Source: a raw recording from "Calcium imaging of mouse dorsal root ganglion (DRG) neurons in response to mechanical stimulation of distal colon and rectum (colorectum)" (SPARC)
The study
The authors image whole DRGs ex vivo, still connected to the colorectum, to characterise colorectal afferents' sensitivity to mechanical and chemical stimuli and locate these neurons in thoracolumbar and lumbosacral ganglia.

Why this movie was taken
It is one of many routine recordings, not selected for what it shows, and may be uneventful. It shows the L2 DRG of a male mouse (23.8 weeks, saline group). VGLUT2 sensory neurons express GCaMP6f (brighter when calcium rises); widefield. The file name indicates mucosal shear, fluid flow along the colorectal lining; onset times are not recorded. Only a small share of a ganglion's neurons serve the colon. Top: fluorescence as deposited, reduced in size. Bottom: same field, aligned, each spot's rise over its baseline relative to its surroundings (black none, white 4%), lightly smoothed in space and time; it hides field-wide changes, and movement, focus shifts or debris can light it up. Rings or crescents there when tissue shifts are probably dust. 175 frames, listed as 0 to 34.8 s, one in 12 kept, so brief events may be missed. Scale unknown; the record's pixel size and frame rate do not fit this file.

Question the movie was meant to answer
Do any neurons in this ganglion change calcium during the recording with colorectal shear, and if so which, where and when?

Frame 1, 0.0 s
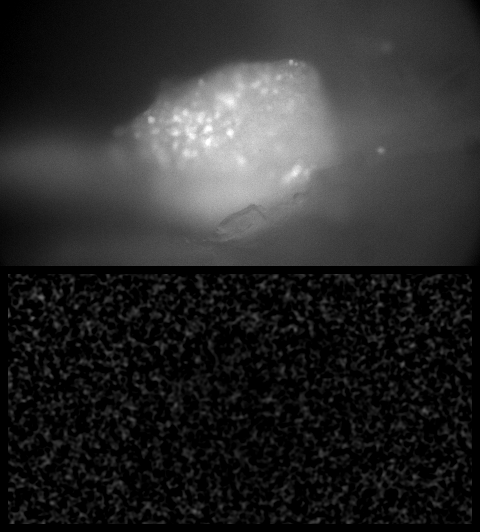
The L2 dorsal root ganglion houses the cell bodies of sensory neurons whose single axon splits, one branch running to peripheral targets and the other to the spinal cord. A few of these neurons innervate the colorectum, still attached here through its nerves. Fluid shear along the mucosa would be expected to depolarise their endings, by direct mechanical gating or perhaps through signals released by the epithelium. Spikes then travel to the ganglion, and if they invade the soma they open voltage-gated calcium channels, so GCaMP6f in VGLUT2 neurons brightens within a fraction of a second and fades more slowly as calcium is cleared. The experiment asks which somata, if any, do this during shear.

At this moment the neurons appear to be at rest. Dozens of rounded somata stand out, crowded along one flank and the upper margin of the ganglion, with a small group at the opposite lower edge, and a hazy band leaving one end is probably a root or nerve. Their steady glow reflects indicator level, resting calcium and depth in this widefield view, so a bright soma is not necessarily a firing one. The relative-change map shows only fine noise throughout, with no soma-sized rise above baseline.

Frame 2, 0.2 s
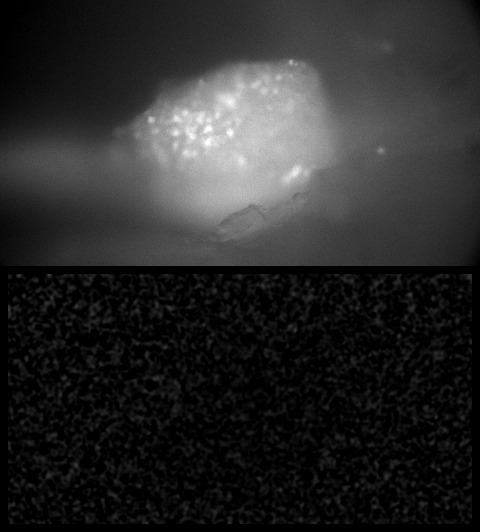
The ganglion's neurons stay at rest over this fifth of a second: the same somata glow at the same relative brightness, and the change map holds only fine grain that does not settle on any cell body. GCaMP6f responds quickly enough that a strong burst in a soma near the surface could have begun to show in this time, so there is no sign of one here. A single spike, or firing in a deep cell, could still be lost in the out-of-focus glow.

Silence is what one would expect without a stimulus, since most DRG neurons are known to fire little or not at all unless their endings are excited. Because the onset of shear was not recorded, this quiet could mean that flow has not started, or that it is on and no visible neuron is responding; the frames cannot separate the two.

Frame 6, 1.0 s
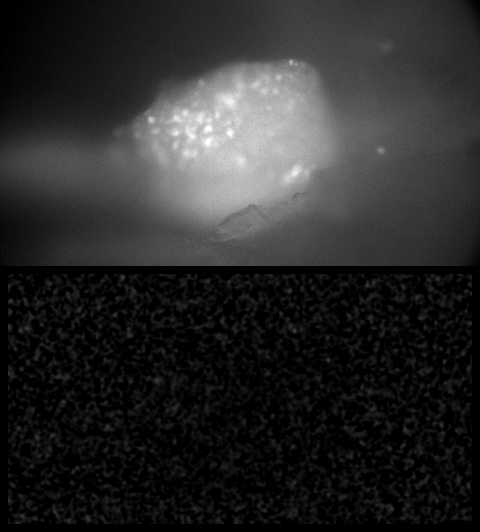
The ganglion's neurons stay essentially quiet through the first second: no soma brightens clearly, and most of the grain in the change map still reshuffles from moment to moment. A burst of spikes would load a soma with calcium faster than it can be cleared, so a responding cell should build up over several tenths of a second and hold its place. The added time makes strong firing in well-focused somata less likely.

Two weak candidates barely exceed the strongest grain. One is a faint speck near the edge of the crowded soma group, toward the hazy root or nerve, which persists from about 0.6 to 1.0 s; the other lies beside a bright soma at the upper margin. Neither goes beyond about one percent or clearly grows, so I would not call them responses. Temporal smoothing can prolong noise, and a slight shift of a bright soma could do the same. Continued growth at either spot would be needed to suggest real calcium entry.

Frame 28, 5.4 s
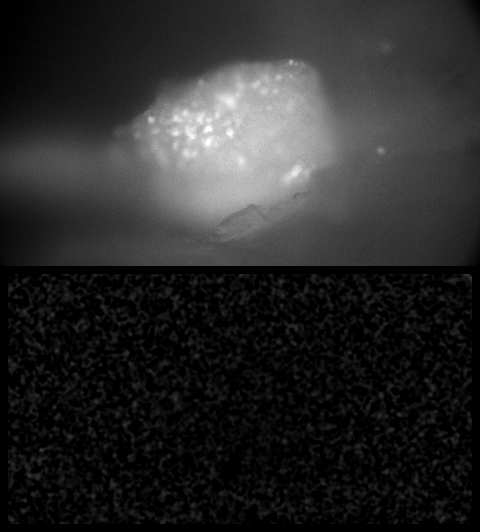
The ganglion's neurons settle to rest by 5.4 s, with no soma showing a calcium rise that builds and holds its place. The weak candidate near the root or nerve end of the crowded group is still faintly there at about 2.2 s, has sunk into the grain by about 2.8 s and does not return; the speck at the upper margin fades over a similar time. Both could be calcium clearing from cells that fired just before recording began. Both also sit beside bright somata, where a small settling of tissue or focus would look the same, so neither counts as a response. Specks just as strong appear briefly at 1.8 s outside the ganglion, where there are no somata.

The longer quiet says more than the first second did. Sustained firing would stack calcium from successive spikes and keep GCaMP6f raised for a second or more, so a tonically active, well-focused neuron that began firing during this interval should have shown by now. Isolated spikes could still rise and fade between the frames kept, and a cell firing steadily from the outset might be absorbed into its own baseline. Whether shear has begun remains unknown.

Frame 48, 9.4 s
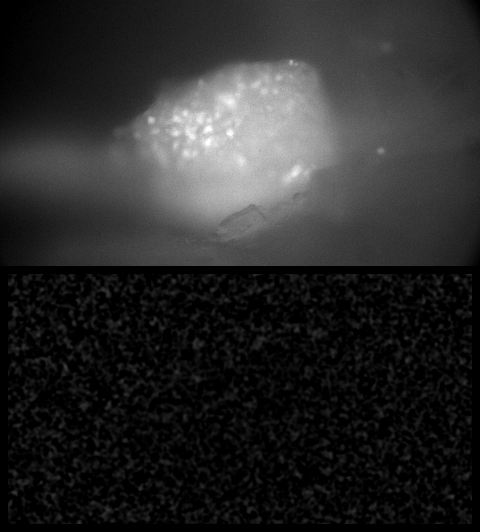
The ganglion's neurons show no detectable calcium response between 5.4 and 9.4 s. The somata keep the same relative brightness, and no soma-sized rise in the change map builds and stays in place. A faint streak at 8.0 s, along the crowded flank, is gone by 8.8 s. The ganglion moves very slightly between about 7 and 10 s, enough to light parts of its upper edge, so a small shift explains such drawn-out marks better than firing.

If shear is already on, the silence would not be surprising. In mouse recordings, purely mucosal afferents, the class tuned to light stroking, make up about a quarter of mechanosensitive units in the pelvic pathway but only about 4% in the splanchnic pathway to thoracolumbar ganglia, where about half are mesenteric afferents that need firmer probing or stretch [PMC6288476]. Tracing from the mouse distal colon found most labelled neurons in L6, with far fewer in S1 and T13 to L1, and did not list L2 among the labelled ganglia [PMC11263295]. So few or no neurons in focus here may be tuned to flow, but an unstarted stimulus fits equally well.

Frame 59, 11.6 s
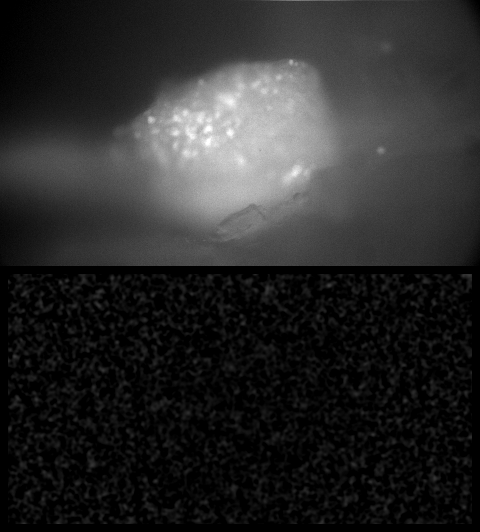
The ganglion's neurons remain quiet from 9.4 to 11.6 s. The crowded flank group, the upper-margin somata and the small lower group all keep their relative brightness, and no soma-sized rise holds its place in the change map.

The grain is somewhat weaker over the ganglion than over the dim surroundings, as expected where more light makes the measurement steadier. A calcium rise of a few percent in a well-focused soma should therefore stand out there, which makes this silence more informative for the surface cells. It says less about deeper neurons, whose signal is diluted by the haze of their neighbours' GCaMP6f, or about a uniform rise across the ganglion, which the map would suppress. Either no shear is acting yet, or it is not driving detectable firing in the visible VGLUT2 neurons.

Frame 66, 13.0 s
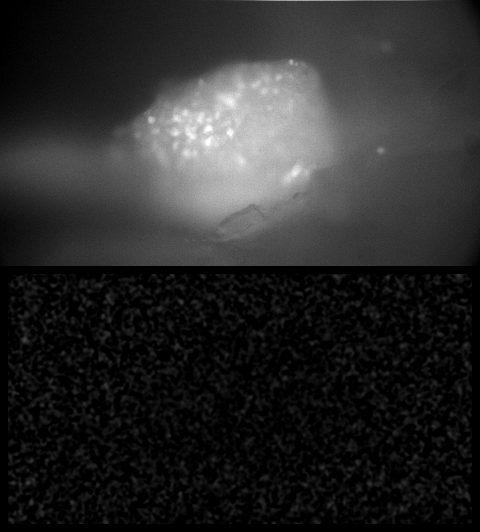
The ganglion's neurons stay quiet from 11.6 to 13.0 s. The somata keep their relative brightness, and the change map shows no soma-sized rise that builds and holds its place. A faint elongated mark near the root or nerve side of the crowded group is present at 11.6 and 11.8 s but gone by 12.0 s. The speck at 13.0 s lies outside the ganglion, where there are no somata in view, so neither looks like calcium entry.

A silent soma does not strictly prove a silent ending. In rodent recordings, spikes in nociceptive fibres can fail at the axon's branch point inside the ganglion, so that fewer reach the spinal branch [PMC9847955]. The soma hangs from that same point on its own stem axon, so some spikes may likewise fail to invade it, although those recordings do not show this. Such failure could hide sparse firing here, but it would less easily hide a strong burst. Unstarted shear, or too few flow-sensitive afferents in focus, remains the simpler explanation.

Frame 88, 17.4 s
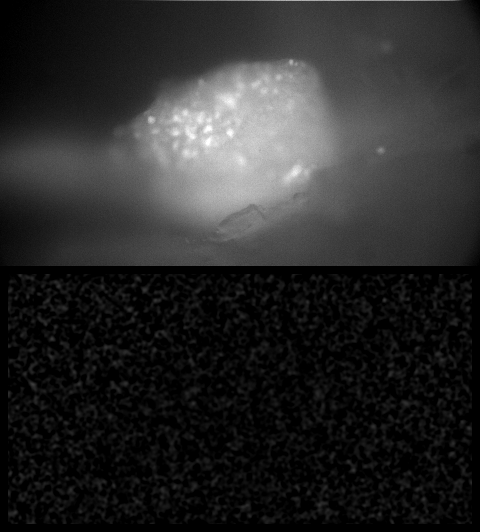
The ganglion's neurons still show no calcium response from 13.0 to 17.4 s, now halfway through the recording. The somata keep their relative brightness. A faint smudge near the root or nerve end of the crowded group at 15.2 s is gone by 16.0 s, and another over that group at 17.4 s barely exceeds the grain, so neither counts as calcium entry.

The absence of slow change is also informative. If flow acted indirectly, for instance through serotonin or ATP released by the epithelium, firing might build over seconds rather than start abruptly. No soma shows such a ramp, so the visible cells give no sign of either a fast mechanical or a slow chemically relayed response. This argues against a strong response so far in well-focused neurons, but it does not show that colorectal endings are insensitive, because shear may not yet have begun.

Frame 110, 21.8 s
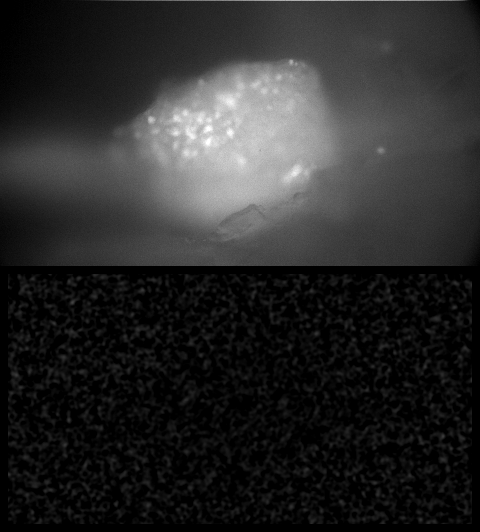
The ganglion's neurons remain quiet from 17.4 to 21.8 s, with the somata keeping their relative brightness. The smudge over the crowded group at 17.4 s is gone by 18.2 s, so it was not the start of a response. A faint slanted streak over the same group at 21.8 s is no stronger than the surrounding grain and is not shaped like a soma.

Even with flow on, some colorectal neurons would be expected to stay silent. In uninflamed mouse preparations, about a third of splanchnic and a quarter of pelvic colorectal afferents are mechanically insensitive, and their share falls after zymosan inflammation [PMC6288476]. This animal is from the saline group, probably the vehicle control for zymosan, so such recruitment would not be expected. That could add to the scarcity of flow-tuned afferents at L2, but these frames cannot test it, and shear that has not yet started would look the same.

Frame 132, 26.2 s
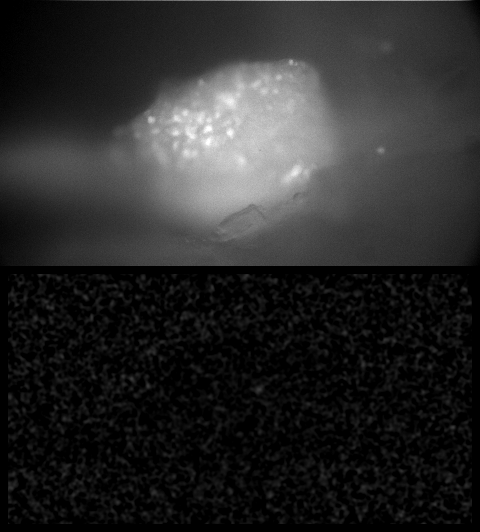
A neuron in the middle of the ganglion begins a small calcium rise at about 25.0 s, the first in the recording to hold its place; the others stay quiet from 21.8 to 26.2 s. Its spot is compact and roughly the size of a soma. It appears within a few tenths of a second, reaches about one percent by 25.2 s, flickers near the grain at about 25.8 s and is clear again at 26.2 s. Persistence at one point for over a second, in a region where the grain is weak, makes it more cell-like than the earlier streaks and smudges.

No sharply outlined soma lies there, only the diffuse glow between the crowded flank group and the opposite margin. If the signal is real, it comes from a neuron whose resting glow does not stand out, because it holds little indicator, has low resting calcium or lies beneath the haze. A step to a small, held level would fit a few spikes a second, each admitting calcium before the last load has cleared. Without a known onset, shear cannot be distinguished from spontaneous firing.

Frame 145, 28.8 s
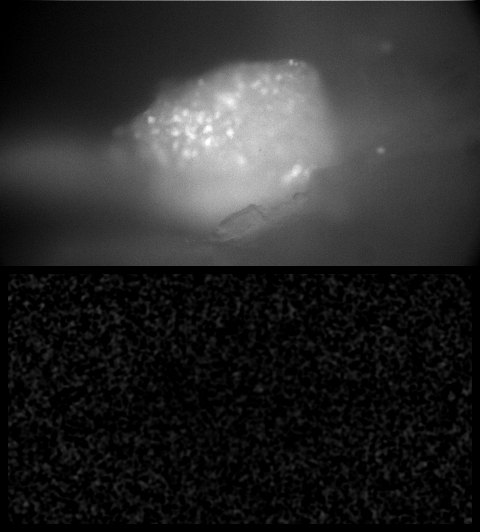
The mid-ganglion neuron keeps its small calcium rise from 26.2 to 28.8 s rather than letting it go. Its spot stays in the same place at about one percent, is clearest at about 26.2 to 27 s, flickers and eases only slightly by 28.8 s. Random noise would not be expected to hold one position for nearly four seconds, so this is very probably a real signal.

A single brief burst would leave a steady decline as pumps and exchangers clear the soma, so a shelf this long fits continued low-rate firing, with calcium entry nearly balanced by removal. Tissue shift is an unlikely cause, because the ganglion moves hardly at all and the spot lies on even glow with no bright soma edge to slide across it. No other neuron joins in. This could be one shear-sensitive afferent answering a maintained flow, or spontaneous firing; without the flow onset, the recording cannot tell.

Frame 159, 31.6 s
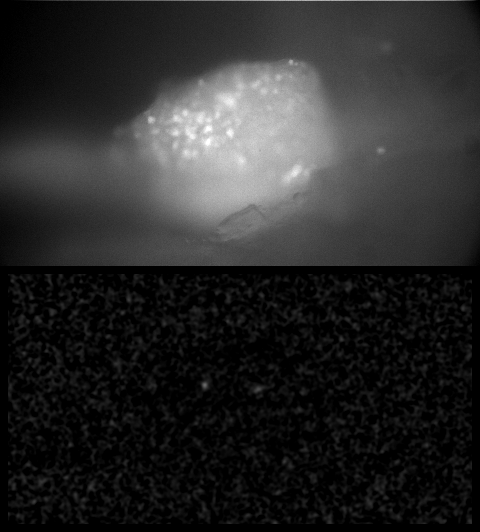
A second neuron, within the crowded flank group beside a bright soma, now raises its calcium and becomes the strongest signal in the field. Its compact spot emerges at about 29.2 s, reaches about one percent by 30.2 s, dips slightly at 30.6 to 30.8 s and then climbs to about one and a half percent by 31.6 s. Build-up over more than two seconds with an interruption would fit repeated spikes or small bursts, each admitting calcium before the last has been cleared.

The mid-ganglion neuron meanwhile sags into the grain at about 30.6 s, then recovers by 31.2 to 31.6 s to slightly above its earlier level. Its return at the same place strengthens the case for a neuron whose firing slackens and resumes. Both cells rise together over the last second, which could reflect a shared drive such as shear, but two cells rising by chance would look the same. The other somata show no matching rise, so any activation is sparse, as expected if few L2 neurons serve the colorectum.

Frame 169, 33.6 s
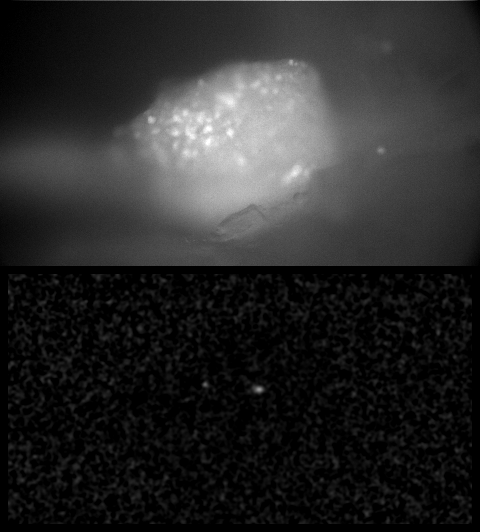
The mid-ganglion neuron now takes up calcium faster than it clears it and overtakes the flank neuron as the strongest signal. Its spot holds a little above one percent until about 32.2 s, then climbs to more than two percent by 33.6 s, its highest level so far. A climb spread over more than a second fits a rising firing rate, with spikes arriving faster than pumps and exchangers can restore the soma, rather than one abrupt volley. The spot is about as narrow as the flank neuron's, so the cell need not be deep; it may simply be dim at rest. Its true rise is probably larger, because haze from neighbours dilutes it.

The flank neuron peaks at about 31.8 s, falls to roughly half by 32.6 to 32.8 s and recovers most of its height by 33.6 s, as intermittent firing would do. The two diverge, so a single focus shift or a tightly shared drive is less likely, though afferents with different thresholds or adaptation could respond differently to one shear stimulus. Other visible somata stay quiet, and spontaneous firing remains possible.

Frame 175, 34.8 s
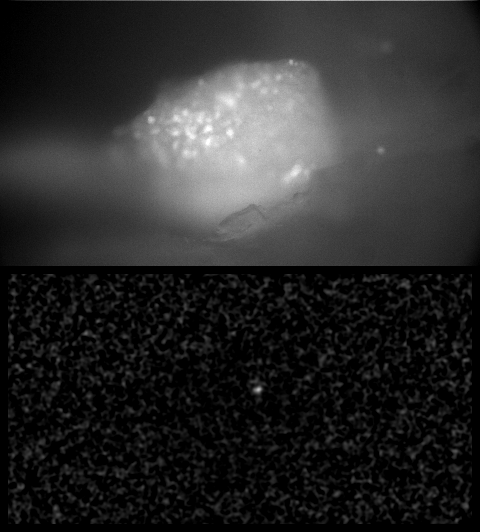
The mid-ganglion neuron is still adding calcium as the recording ends, while the flank neuron returns to rest. The mid-ganglion spot stays fixed and goes on rising, more slowly, from just over two percent at 33.6 s to nearly three percent in the last half second. Entry therefore still outpaces removal, as continued and probably quickening firing would require; recording stops before any peak or recovery. The flank spot fades into the grain by about 34.2 to 34.4 s, as expected if firing stopped and its pumps caught up. The coarser grain at 34.8 s covers the whole field, probably because smoothing has fewer frames to average there, so it is not a ganglion response.

Overall, one neuron very probably became active from about 25 s, with a lull near 30.6 s and a climb to the end. A second was probably active from about 29 to 34 s, and no other visible soma clearly responded. In a distension recording of this ganglion at the same focus, neither site changes, although other neurons do. That would suit afferents tuned to the mucosa rather than to stretch, but without the flow onset, spontaneous firing remains possible.

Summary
Colorectal afferents turn mechanical force at their endings into spikes. When spikes invade the soma in the ganglion, calcium enters through voltage-gated channels and GCaMP6f brightens. Calcium is then pumped out or sequestered, and repeated spikes stack their calcium.

The visible VGLUT2 neurons of this L2 ganglion showed no convincing response from 0 to about 25 s; faint specks came and went, two of them lingering for the first two or three seconds beside bright somata. At about 25.0 s a soma-sized signal appeared at mid-ganglion and held near one percent until about 29 s. It sagged near 30.6 s, recovered by 31.2 s, climbed from about 32.2 s to more than two percent at 33.6 s and was still rising, near three percent, when recording stopped. This is very probably a neuron firing at a low rate and then faster. A second neuron, within the crowded flank group beside a bright soma, probably had a weaker, fluctuating rise from about 29.2 s and was at rest by about 34.4 s. The other visible somata stayed quiet, so any activation was sparse and late.

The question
The movie answers this partly. One neuron, at mid-ganglion, very probably raised its calcium from about 25.0 s to the end, with a lull near 30.6 s, best seen from 33.6 to 34.8 s. A flank neuron probably rose from about 29.2 to 34.2 s, peaking at about 31.8 s at just over one and a half percent, with a dip to half near 32.8 s. No other soma clearly responded. Tissue movement is too small and the spots too fixed to explain either signal readily, though a slow focus effect is not fully excluded. The movie does not show that shear was the cause, because flow onset is unknown and spontaneous firing remains possible. Both rises are also slow: a related study of VGLUT2/GCaMP6f ganglia scored transients that rose 3% within 200 ms [PMC6513768], and neither signal here rises nearly that fast. Brief, deep or ganglion-wide changes could have been missed.

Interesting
1. The mid-ganglion neuron went from a small held level to a climb that had not peaked when recording stopped. This could mean slow recruitment, for example by epithelial mediators, or irregular spontaneous firing. Confidence is fairly high in the pattern and low in the cause. Repeated shear with logged onsets, longer recordings and serotonin or ATP receptor blockers would test it.

2. Neither active site changed in a distension recording of the same ganglion at the same focus, in which two other neurons rose. In lumbosacral ganglia, cells that answer shear but not distension are classed as mucosal afferents [PMC6513768], yet these are rare in the splanchnic supply [PMC6288476]. The match is suggestive only: one trial of each, and no response appeared in another shear recording at a different focus. Repeated trials of both stimuli on the same cells would settle it.

3. The most active neuron lies outside the brightly labelled group and has no sharp outline, so resting brightness did not predict activity. Its signal is about as narrow as that of cells in focus, so little indicator or low resting calcium is at least as likely as depth. I am fairly sure of the mismatch and unsure why. Focal stacks, retrograde tracing from the colon and a depolarising potassium challenge could separate these.

